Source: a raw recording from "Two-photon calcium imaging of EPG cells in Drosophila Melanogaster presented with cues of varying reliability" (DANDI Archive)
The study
The authors image EPG head-direction (compass) neurons in head-fixed Drosophila walking on an air-supported ball, and ask how cue reliability shapes the head-direction signal and how cues are combined and learned.

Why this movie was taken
One of many recordings with a closed-loop visual cue (moving with the fly's own turns) whose contrast changes every 200 s; not selected for its content. Adult female, fly 9, 60D05/GCaMP7f; GCaMP7f brightens with calcium. The protocerebral bridge runs across the frame; each half maps the full circle of directions. Top: fluorescence, mean of 12 planes. Bottom: same view, rise above each pixel's 20th percentile in this clip; leftover brain movement also shows there. Clip 0 to 59.46 s, 183 frames (about 0.33 s apart, 3 volumes averaged each), rigid motion correction, smoothed, fixed contrast; depth is lost, no scale recorded, view rotated and possibly mirrored. Darkness until 19.8 s, then bright stripe. Recorded cumulative heading (degrees): 0 at 0 s, -83 at 1.5 s, -115 at 6 s, -35 at 12 s, -32 at 18 s, -130 at 19.5 s, about -120 from 22.5 to 33 s, 46 at 37.5 s, -5 at 40.5 s, 109 at 46.5 s, 372 at 51 s, 250 at 58.5 s.

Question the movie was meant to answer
How does EPG activity along the bridge relate to the fly's turning and to the change of visual cue?

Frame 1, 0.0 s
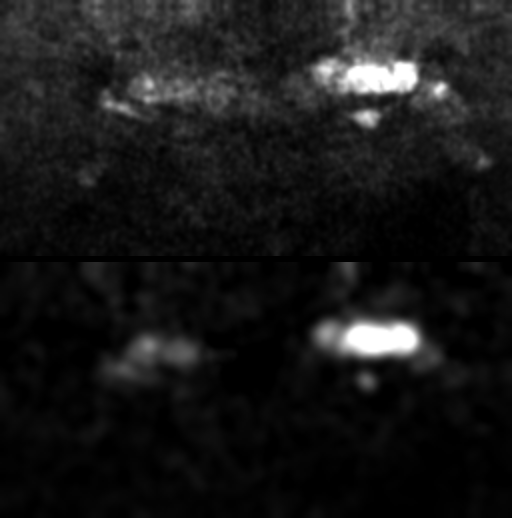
The fly's compass holds a heading estimate in darkness, with EPG neurons in one half of the protocerebral bridge strongly active. Each EPG neuron has its dendrites in a wedge of the ellipsoid body and sends an axon to one bridge glomerulus. Because each half-bridge maps the full circle, one heading normally produces two matched bumps. From other work, mutual excitation with PEN neurons and broad inhibition, including from Delta7 neurons in the bridge, keep the bump compact; PEN neurons shift it as the fly turns, and ring neurons anchor it to visual cues through plastic inhibitory synapses.

Here GCaMP7f reports high calcium in a few adjacent glomeruli midway along one half, while the other half has a much weaker patch in its middle-to-outer part. Both stand out in the change map, so this is probably one bump seen twice. The imbalance could reflect unequal expression, imaging depth or a real side bias, and one frame cannot separate these. The small spot beside the strong bump is probably a neurite.

With no cue, self-motion must be updating the compass, and a turn of about 83 degrees is about to test this. The stripe at 19.8 s then tests whether vision resets or steadies the bump.

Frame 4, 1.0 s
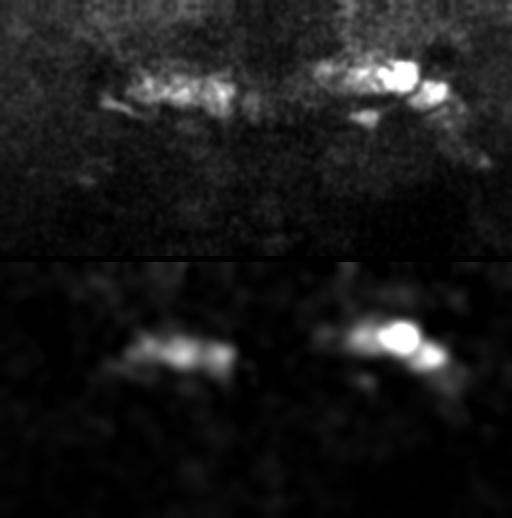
The compass is rotating in darkness as the fly turns, with activity handed from one group of EPG neurons to their neighbours. In the strong half-bridge, calcium falls in the glomeruli nearer the midline, mostly after 0.3 s, while the next one outward steadily brightens. In the weaker half, activity spreads toward the midline. Both bumps therefore move the same way along the whole bridge, as expected if each half repeats the same map, which supports one heading seen twice.

The shift is about one glomerulus, nominally 45 degrees, within a turn reaching -83 by 1.5 s. With no cue, turn signals through PEN neurons are the likely driver. GCaMP decay probably leaves a trail in the glomeruli just vacated.

The imbalance narrows as the bumps move, so a fixed difference between halves is not the whole explanation; unequal glomeruli or turn-related drive could contribute. The nearby spot dims along with the inner glomeruli, fitting a neurite of those cells.

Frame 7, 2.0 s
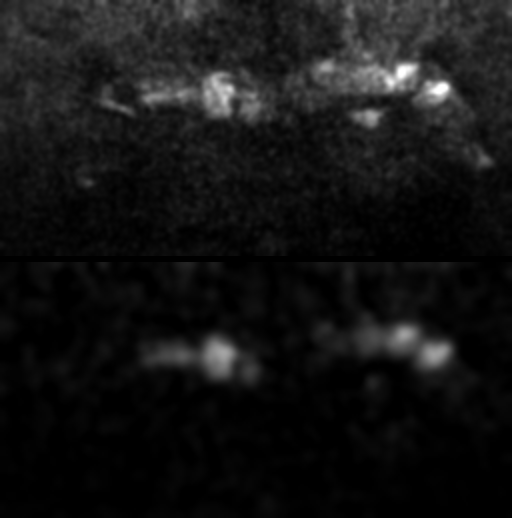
The compass finishes its rotation, then the bump weakens almost in place. Up to 1.3 s EPG activity is still being handed on: the outer glomerulus of the stronger half becomes nearly as active as its inner neighbour, while in the other half the peak passes to a glomerulus nearer the midline and the next one begins to light up. After that the peaks barely move, but calcium falls in both halves, most sharply in the stronger one.

This fits the recorded turn, which reaches -83 degrees by 1.5 s and adds only about 32 more by 6 s. Bump strength rises with rotation speed in other work, so less turn-related drive, probably through PEN neurons, could explain a fall that GCaMP decay smooths. The fly's speed is not shown, so this is a guess.

The halves are now nearly equal, favouring turn- or glomerulus-dependent imbalance. The nearby spot persisted to 1.6 s as the inner glomeruli faded, weakening my assignment of it to those cells.

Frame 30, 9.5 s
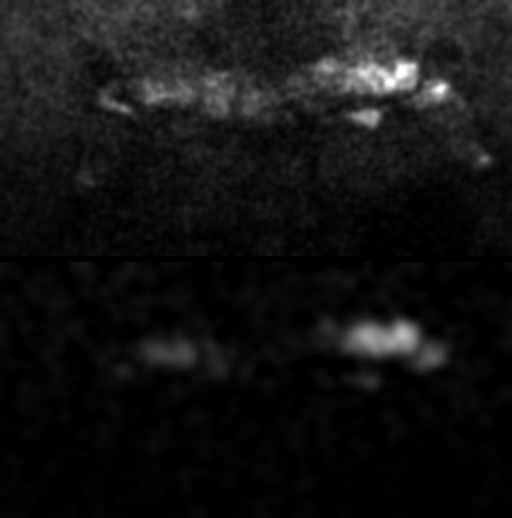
The compass creeps on with the slow end of the turn, then reverses when the fly does, still in darkness. Up to 5.9 s, EPG activity passes onto the next glomerulus nearer the midline in one half and out along the lateral arm of the other, as expected for the step from -90 to -115 degrees. From 6.9 s both bumps retreat together, and by 9.5 s they lie within about half a glomerulus of where they started, as heading climbs through its recorded -76 at 7.5 s toward -35 at 12 s. Self-motion input, probably through the PEN neurons of opposite turn preference, can therefore move the bump both ways without a landmark.

Calcium comes in pulses, at 5.2 and 6.9 s around the swing to -115 and back, with troughs at 4.6 and 7.5 s and a decline to 9.5 s. The pulses fit turn-related drive, but the trough at 7.5 s falls while the fly is turning back, so it is not the only influence.

The halves stay nearly equal from 3.3 to 6.5 s, and the imbalance returns with the starting position although the turn is now opposite. That favours unequal glomeruli over turn direction. The nearby spot is brightest at 6.9 and 8.5 s, so its source remains unclear.

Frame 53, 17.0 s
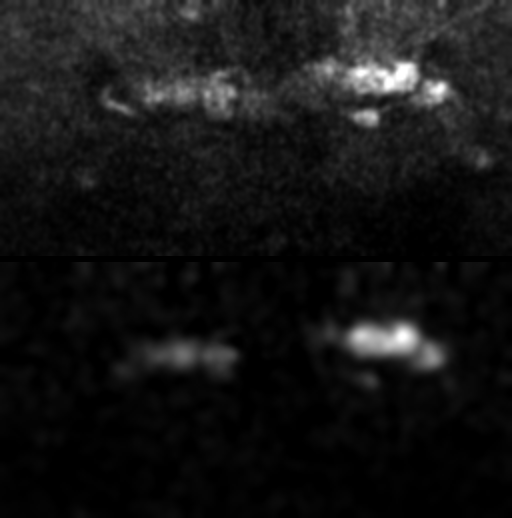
The compass holds its heading in darkness, apart from one brief excursion, while the strength of the signal changes. From 12.1 to 15.4 s the same EPG glomeruli stay active in both halves, as expected when recorded heading is flat at -35 to -36 degrees from 12 to 15 s. Recurrent excitation with broad inhibition probably sustains this bump without a landmark.

EPG calcium falls to a low around 14 to 15 s. It recovers with movement: at 16.0 to 16.7 s activity leans about half a glomerulus outward to the bend of the lateral arm in the stronger half and toward the midline in the other, then returns by 17.0 s. Both halves agree on a small negative turn, matching recorded heading of -43 degrees at 16.5 s between -35 and -32, so this is the compass following a turn of about ten degrees rather than noise.

Strength falls while heading is steady and rises with the small turn, which fits the earlier link to turning. Calcium is stronger still at 17.0 s, when the bump is back in place, so forward walking or arousal could contribute. The imbalance persists wherever the bump sits midway along the strong half, fitting unequal glomeruli.

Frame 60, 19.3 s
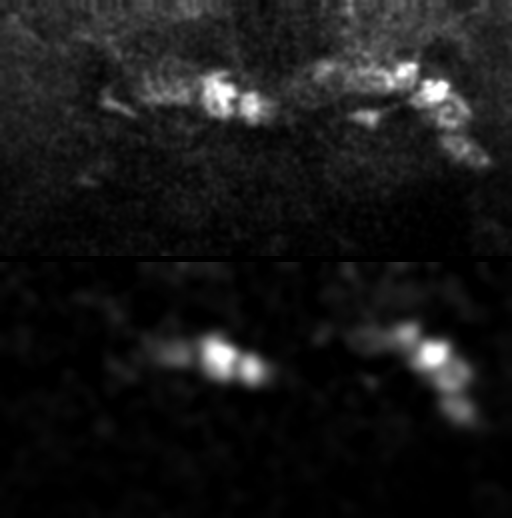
The compass makes a fast rotation in darkness just before the stripe appears, so self-motion, not vision, must be driving it. Until 18.6 s the EPG bump holds, with a slight inward extension at 18.3 s in the stronger half while the other half fades. By 18.9 s activity jumps, and by 19.3 s the peak has passed to the next outer glomeruli and down the lateral arm in one half, and to glomeruli nearer the midline in the other. Recorded heading falls from -32 at 18 s to -130 degrees at 19.5 s, nominally about two glomeruli. The dim trail in the vacated glomeruli is probably GCaMP decay.

The direction matches the first negative turn, and the bump again reaches the region occupied near -115 degrees, so the heading-to-bridge offset seems roughly preserved without a landmark.

Calcium rises sharply in the weaker half as the bump moves, partly restoring the link to turn speed. Near-equal halves here again suggest that their imbalance depends on which glomeruli are active.

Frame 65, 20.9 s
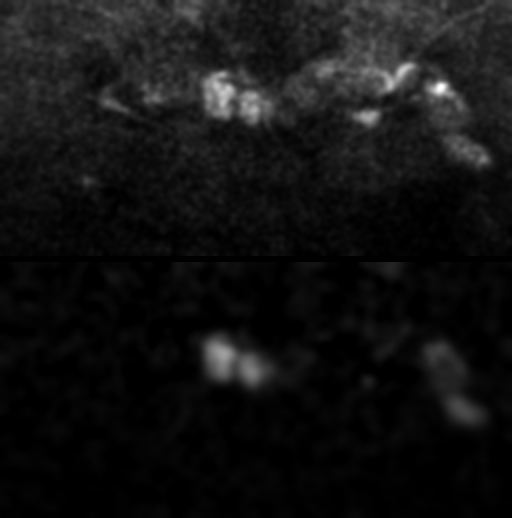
The compass settles after the fast turn, and the stripe's appearance at 19.8 s does not visibly make it jump. Calcium was already falling by 19.6 s and keeps falling in both halves, while the dim trail in the vacated glomeruli disappears. The remaining EPG activity therefore weighs slightly further in the turn's direction: the two glomeruli near the midline in one half become a little more nearly equal, and the outer end of the lateral arm now matches or exceeds its inner neighbours in the other. GCaMP decay in the vacated glomeruli is the likeliest reason, since recorded heading goes no further in that direction (-130 degrees at 19.5 s, -127 at 21 s, -119 at 22.5 s); a small lag of the compass behind the fly could add to it.

Less turn-related drive probably explains the dimming. An unmoved bump could mean the stripe agrees with the existing estimate, or that ring-neuron input has not yet shifted it; about one second cannot separate these.

The imbalance now flips clearly in favour of the other half, where the halves were about equal near -115 degrees at 5.9 s. That supports unequal glomeruli, although a slight focus shift may exaggerate the lateral arm's loss.

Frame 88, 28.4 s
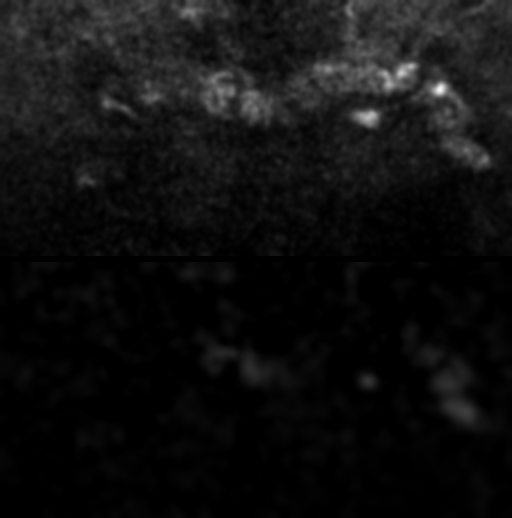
The compass holds its direction while the bump fades to a fraction of its strength but does not disappear, as expected for a fly whose recorded heading stays within about two degrees of -120 from 22.5 s. The same EPG glomeruli stay active in both halves. The pair near the midline trades dominance between 24.5 and 27.4 s, so this is fluctuation rather than a steady shift. Calcium drops by 23.5 s, partly recovers near the midline at 24.5 and 26.1 s, and is low again at 28.4 s. Measured against their level when the bump is elsewhere, these glomeruli still keep roughly a quarter to a half of their rise at 19.3 s, so a weak, localized bump persists; the change map makes it look emptier than it is.

A decline over several seconds is too slow for GCaMP7f decay alone, so EPG firing is probably falling as turning, and perhaps walking, stops. In other work brighter cues strengthen the bump; here any such gain does not prevent the loss. The stable position cannot show visual anchoring, because the heading is not changing.

The midline pair loses more than the lateral arm, so unequal glomeruli alone cannot explain the imbalance, although a small focus shift may contribute. The nearby spot persists as the bump fades, suggesting a separate source.

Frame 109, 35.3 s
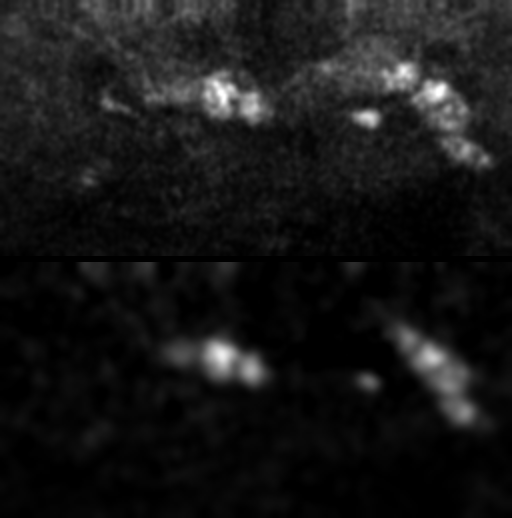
The compass wakes up before it rotates, then starts moving back as the fly begins a large positive turn. EPG calcium stays near its low until 32.0 s, creeps up at 32.3 to 32.7 s and rises clearly in the midline pair by 33.0 s, while recorded heading is -122 degrees. Net turning therefore cannot be the trigger; walking onset, arousal or small turns probably are. The bump strengthens in the glomeruli that had stayed weakly active through the pause, so the heading estimate was probably held by low EPG activity rather than rebuilt, though the visible stripe could have helped.

From 33.3 to 34.6 s both bumps lean about half a glomerulus further in the negative-turn direction, toward the midline in one half and the tip of the lateral arm in the other. Recorded heading is only -127 degrees at 34.5 s, so a brief turn between samples or a small error in the estimate could explain this. By 35.3 s both have reversed and brightened, with activity spreading outward from the midline pair and inward along the lateral arm. This matches heading rising through -64 at 36 s to 46 degrees by 37.5 s, but self-motion and the moving stripe now agree, so their contributions cannot be separated.

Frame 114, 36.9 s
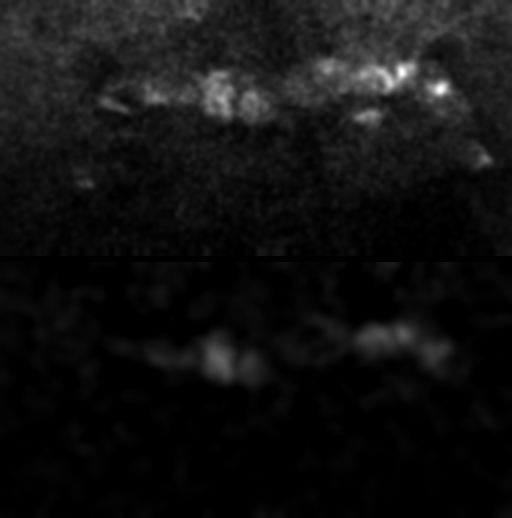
The compass swings back with the fly's large positive turn, then stalls and loses strength and sharpness. By 35.6 s EPG activity has mostly left the tip of the lateral arm and concentrated in the two glomeruli at its bend; in the other half the inner member of the midline pair fades as its outer neighbours take over. This is the pattern seen near -83 degrees, and recorded heading is -64 at 36 s. The first half is again the brighter one, as when these glomeruli were active earlier, supporting unequal glomeruli.

From 36.3 s activity along the first half spreads toward the midline, while calcium falls in both halves to less than half by 36.9 s. The other half does not match: its peak stays put and the inner member of its pair regains weight. The halves therefore no longer give one clean shift, although 110 degrees of turning, nominally two to three glomeruli, are recorded between 36 and 37.5 s.

A brief pause in the turn before its fast final part would explain both the fading and the nearly unmoved peak; the heading samples are too sparse to show one. Fast rotation smeared by averaging and GCaMP decay, or stripe input that conflicts with self-motion, could also broaden the bump. The fading nearby spot suggests that a focus shift contributes.

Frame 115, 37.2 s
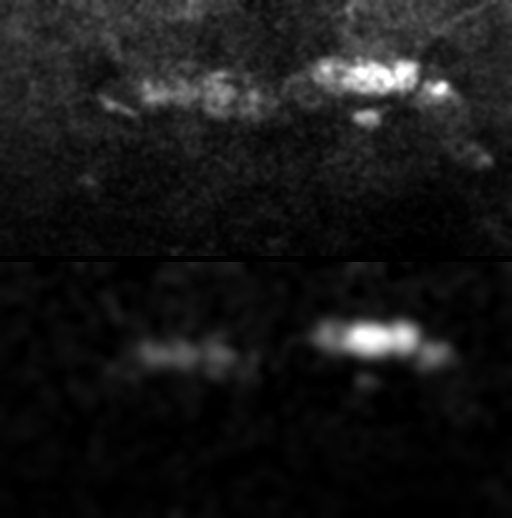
The compass regains a strong, coherent bump as the fly's large positive turn nears its recorded 46 degrees at 37.5 s. In one half-bridge, the EPG glomeruli midway along brighten sharply and activity extends to the next one nearer the midline, while the glomerulus at the bend of the lateral arm gains much less. In the other half, the innermost glomeruli fade and activity spreads outward.

Both halves therefore move in the positive-turn direction again, so the mismatch at 36.9 s was brief, more likely a smeared, weak bump in fast rotation than a lasting conflict between cues. Self-motion and the stripe still agree, so either could drive this.

The strong bump is back roughly in the glomeruli active at the start, and the large imbalance returns with it, as unequal glomeruli predict. A jump this fast probably reflects renewed EPG firing, although the nearby spot also brightens, so a slight focus shift may add to it.

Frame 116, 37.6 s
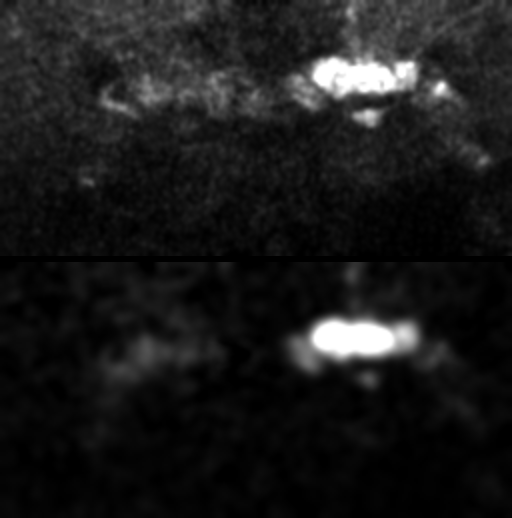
The compass moves about one more glomerulus in the positive-turn direction and its signal strengthens further in one half-bridge. There, the EPG glomerulus on the midline side of the old peak becomes as active as the peak itself, and the next one inward begins to light up, while the outer glomeruli and the bend of the lateral arm fade. In the other half, activity leaves the inner glomeruli and a weak trace remains farther out. Both halves again agree on the shift.

Recorded heading is 46 degrees at 37.5 s, nominally one glomerulus past the start, and the bump now lies about that far inward of its starting glomeruli. The heading-to-bridge offset thus seems roughly preserved through the period of weak activity, though self-motion and the stripe cannot be separated.

The nearby spot also brightens, so a slight focus shift may add to the gain, but it cannot explain glomeruli rising on the inner side while the outer ones fade; EPG firing probably rose where the bump arrived. The halves diverge further, consistent with unequal glomeruli, but side-specific turn drive remains possible.

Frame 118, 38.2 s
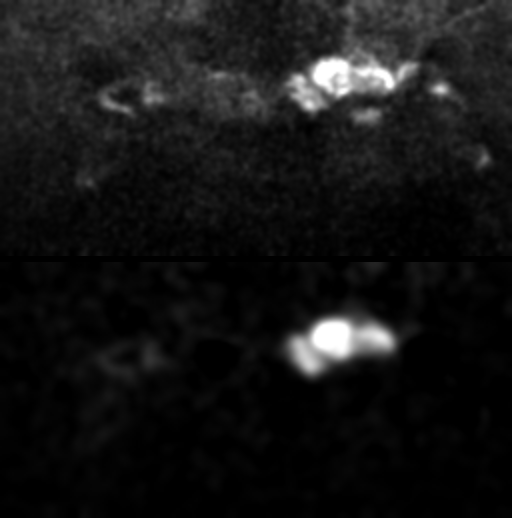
The compass creeps a little further in the positive-turn direction, probably finishing the large turn, while its total signal falls. In the strong half-bridge, EPG calcium drains stepwise from the outer side, first from the outermost active glomerulus and then from its inner neighbour, while the glomerulus nearest the midline brightens in both steps. One glomerulus between them stays strong and is now the clear peak, so the shift is perhaps half a glomerulus. In the other half, the weak trace shrinks back to its outer end, which agrees in direction.

The outer fade over about 0.6 s fits GCaMP7f decay after firing has moved on, so the broad bump at 37.6 s probably included a trail from fast rotation. The nearby spot also dims, so a focus shift may add to the loss, but it cannot explain the inner gain.

Heading passes 46 degrees at 37.5 s and is -5 by 40.5 s, so a preserved offset predicts that the bump will soon reverse outward.

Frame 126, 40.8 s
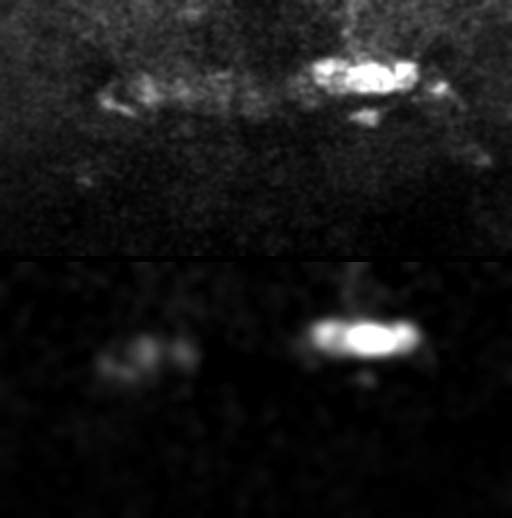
The compass makes the outward reversal that a preserved offset predicted, but as a late step rather than a slow return. Until 39.9 s the EPG bump holds, with the same glomerulus at its peak while its midline-side neighbour dims and its outer one fluctuates. By 40.5 s the peak has passed to that outer neighbour, the next one outward has lit up, and the glomerulus nearest the midline is almost silent. In the other half, calcium rises and spreads toward the midline by 40.8 s, so both halves agree on a negative turn.

The shift is about one glomerulus, as expected for recorded heading falling from 46 to -5 degrees. The stripe and self-motion agree here, so either could drive it.

Activity strengthens in both halves with the step, again consistent with turn-related drive. The nearby spot and a faint thread leading away from the bump brighten too, partly restoring the idea that the spot is a neurite of these cells, though a small focus shift could contribute.

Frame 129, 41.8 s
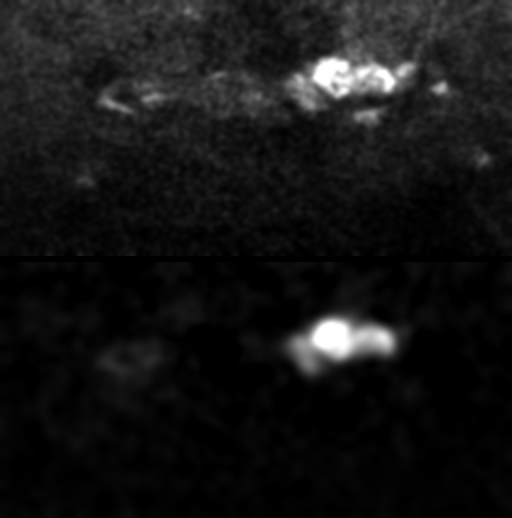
The compass reverses again and moves about one glomerulus in the positive-turn direction. In the strong half-bridge, the EPG bump holds until 41.2 s. By 41.5 s the peak's midline-side neighbour has become as active as the peak, while the outermost active glomerulus fades. By 41.8 s that neighbour is the clear peak, the old one has dimmed, and the next glomerulus inward has lit up. In the other half, the innermost patch disappears first, leaving a weak trace farther out, so both halves agree.

This fits heading rising from -5 degrees at 40.5 s to 109 at 46.5 s, and returns the bump roughly to where it lay near 46 degrees. The offset therefore still seems preserved, although PEN input and the moving stripe could each drive the shift.

The thread and nearby spot fade with the outer glomeruli, modestly supporting neurites of those cells. A small focus shift could contribute but cannot explain the inner gain.

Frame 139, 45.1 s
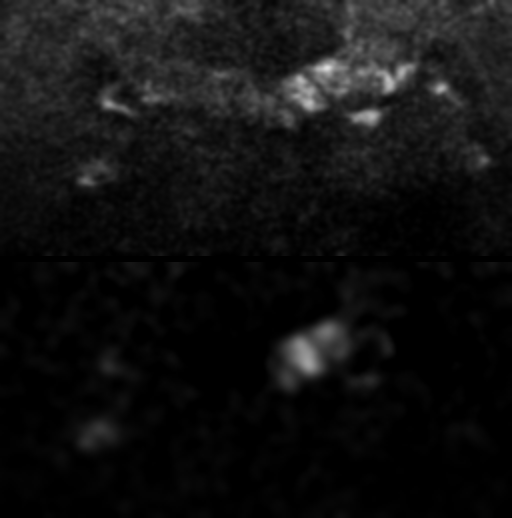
The compass finishes a positive turn, handing activity over gradually, and its signal then weakens as the fly stops turning. In the strong half-bridge, the outermost active EPG glomerulus nearly empties by 43.5 s while the peak's midline-side neighbour brightens to match it. That neighbour leads from 44.1 s, and the next one inward is faintly active. In the other half, the trace farther out shrinks, and by 44.1 s a new patch appears at the end of its lateral arm. Both halves therefore agree, and this arm is recruited for the first time in this turn.

The bump has moved nearly two glomeruli since 40.8 s, about right for recorded headings of -5 degrees at 40.5 s, 102 at 43.5 s and 110 at 45 s. Its last small shift comes when the heading is already almost flat, as expected if GCaMP decay in the vacated glomeruli lags behind firing. PEN input and the stripe still cannot be separated.

Most of the dimming follows 43.5 s, when turning has nearly stopped, again linking bump strength to turning. The nearby spot brightens although the outer glomeruli are quiet, so it is probably not simply a neurite of those cells; a focus shift may contribute.

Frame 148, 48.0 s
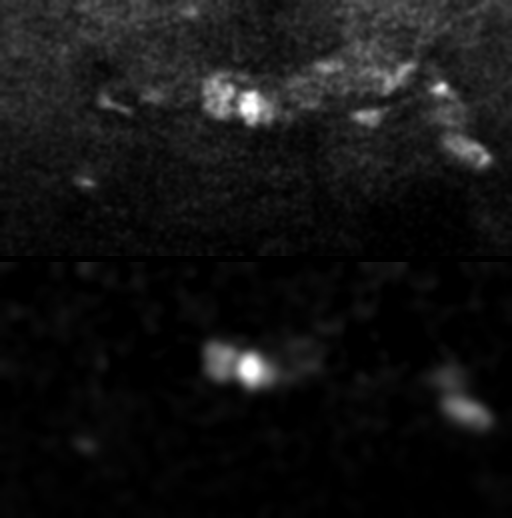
The compass strengthens in place, then makes a fast positive turn and wraps around its circle. EPG calcium is lowest around 45.4 to 46.1 s, while recorded heading is flat at 109 degrees, then rises in the same glomerulus of the strong half from 46.7 to 47.4 s. By 47.7 s glomeruli around the midline are active beside the dimming old peak, and the outer lateral arm of the strong half lights up at the same time. By 48.0 s the old peak is nearly empty, activity extends one glomerulus farther in the same direction, the next one inward on that arm joins faintly, and the other half's outer arm fades.

The bump thus leaves one end of each half's map and re-enters at the other, as expected if the ellipsoid body closes the circle. The move is perhaps two to three glomeruli, fitting the recorded rise of 99 degrees between 46.5 and 48 s. Heading is then 208 degrees, equivalent to -152. The inner member of the midline pair and the tip of the arm lead, slightly beyond the pattern seen at -130 degrees (19.3 s), as a preserved offset predicts.

Brightening with the jump fits turn-related drive, though unequal glomeruli could contribute; PEN input and the stripe still agree.

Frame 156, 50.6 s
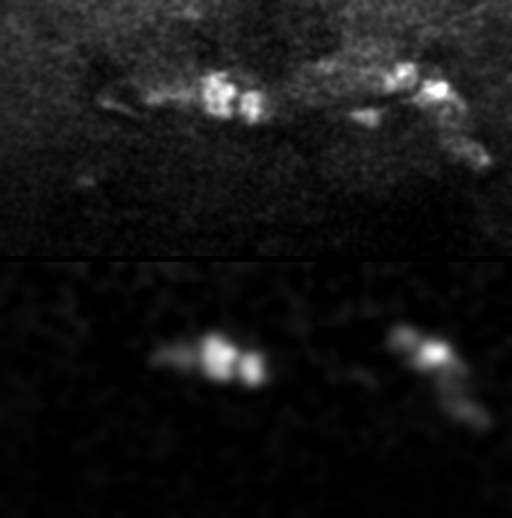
The compass completes most of a full circle, carrying the EPG bump back toward its starting glomeruli after pausing briefly. Until 49.0 s the bump barely moves and calcium falls, clearing the faint trail inward of the midline pair. At 49.3 s activity brightens and moves on: the outer member of that pair catches up with its inner neighbour and leads by 49.7 s, while in the other half the peak passes from the tip of the lateral arm to its bend. At 50.3 s both halves dim and the pair is nearly even again, which could be a brief pause, a small turn or fluctuation. By 50.6 s both brighten, with activity spreading outward from the pair and inward past the bend.

Both halves signal a positive turn, matching heading rising from 208 degrees at 48 s through 291 at 49.5 s to 372 at 51 s. That last value equals 12 degrees, yet the peak still sits one to two glomeruli short of its starting place. A compass lagging behind a fast turn, GCaMP decay, turning still unfinished at 50.6 s, or a drifted offset could explain this. PEN input and the stripe still agree, so neither can be singled out.

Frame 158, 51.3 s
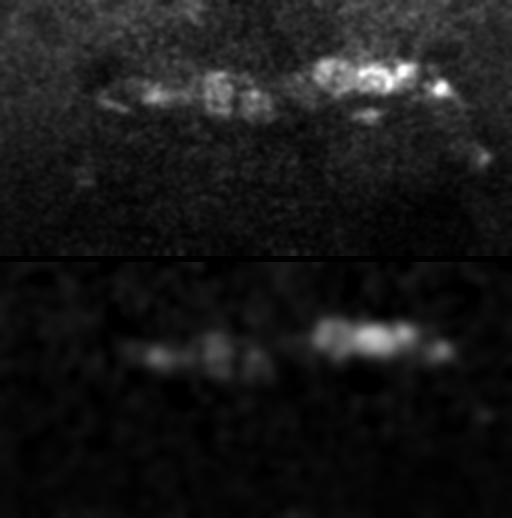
The compass completes its full circle, as EPG activity sweeps back into roughly the glomeruli active at the start. In the half with the lateral arm, the peak passes from the bend to its inner neighbour by 51.0 s and one glomerulus farther inward by 51.3 s, while the arm beyond the bend empties. In the other half, the pair near the midline fades until a weaker patch farther out equals it, so both halves agree on a positive turn.

Recorded heading at 51 s is already 372 degrees, equivalent to 12, while the bump arrives a few tenths of a second later. That favours a lagging compass or indicator over a drifted offset as the cause of the earlier shortfall. PEN input and the stripe still agree.

At 51.0 s the bump is broad with a lower peak, although the summed signal has not fallen. Averaging during fast rotation and calcium decay in vacated glomeruli probably spread it, as suggested at 36.9 s, but here the halves stay matched and the signal is not lost; a brief brightening of the whole field adds slightly to the breadth.

The imbalance returns with the starting position, again supporting unequal glomeruli. The nearby spot does not brighten with the adjacent glomeruli, so it is probably not their neurite.

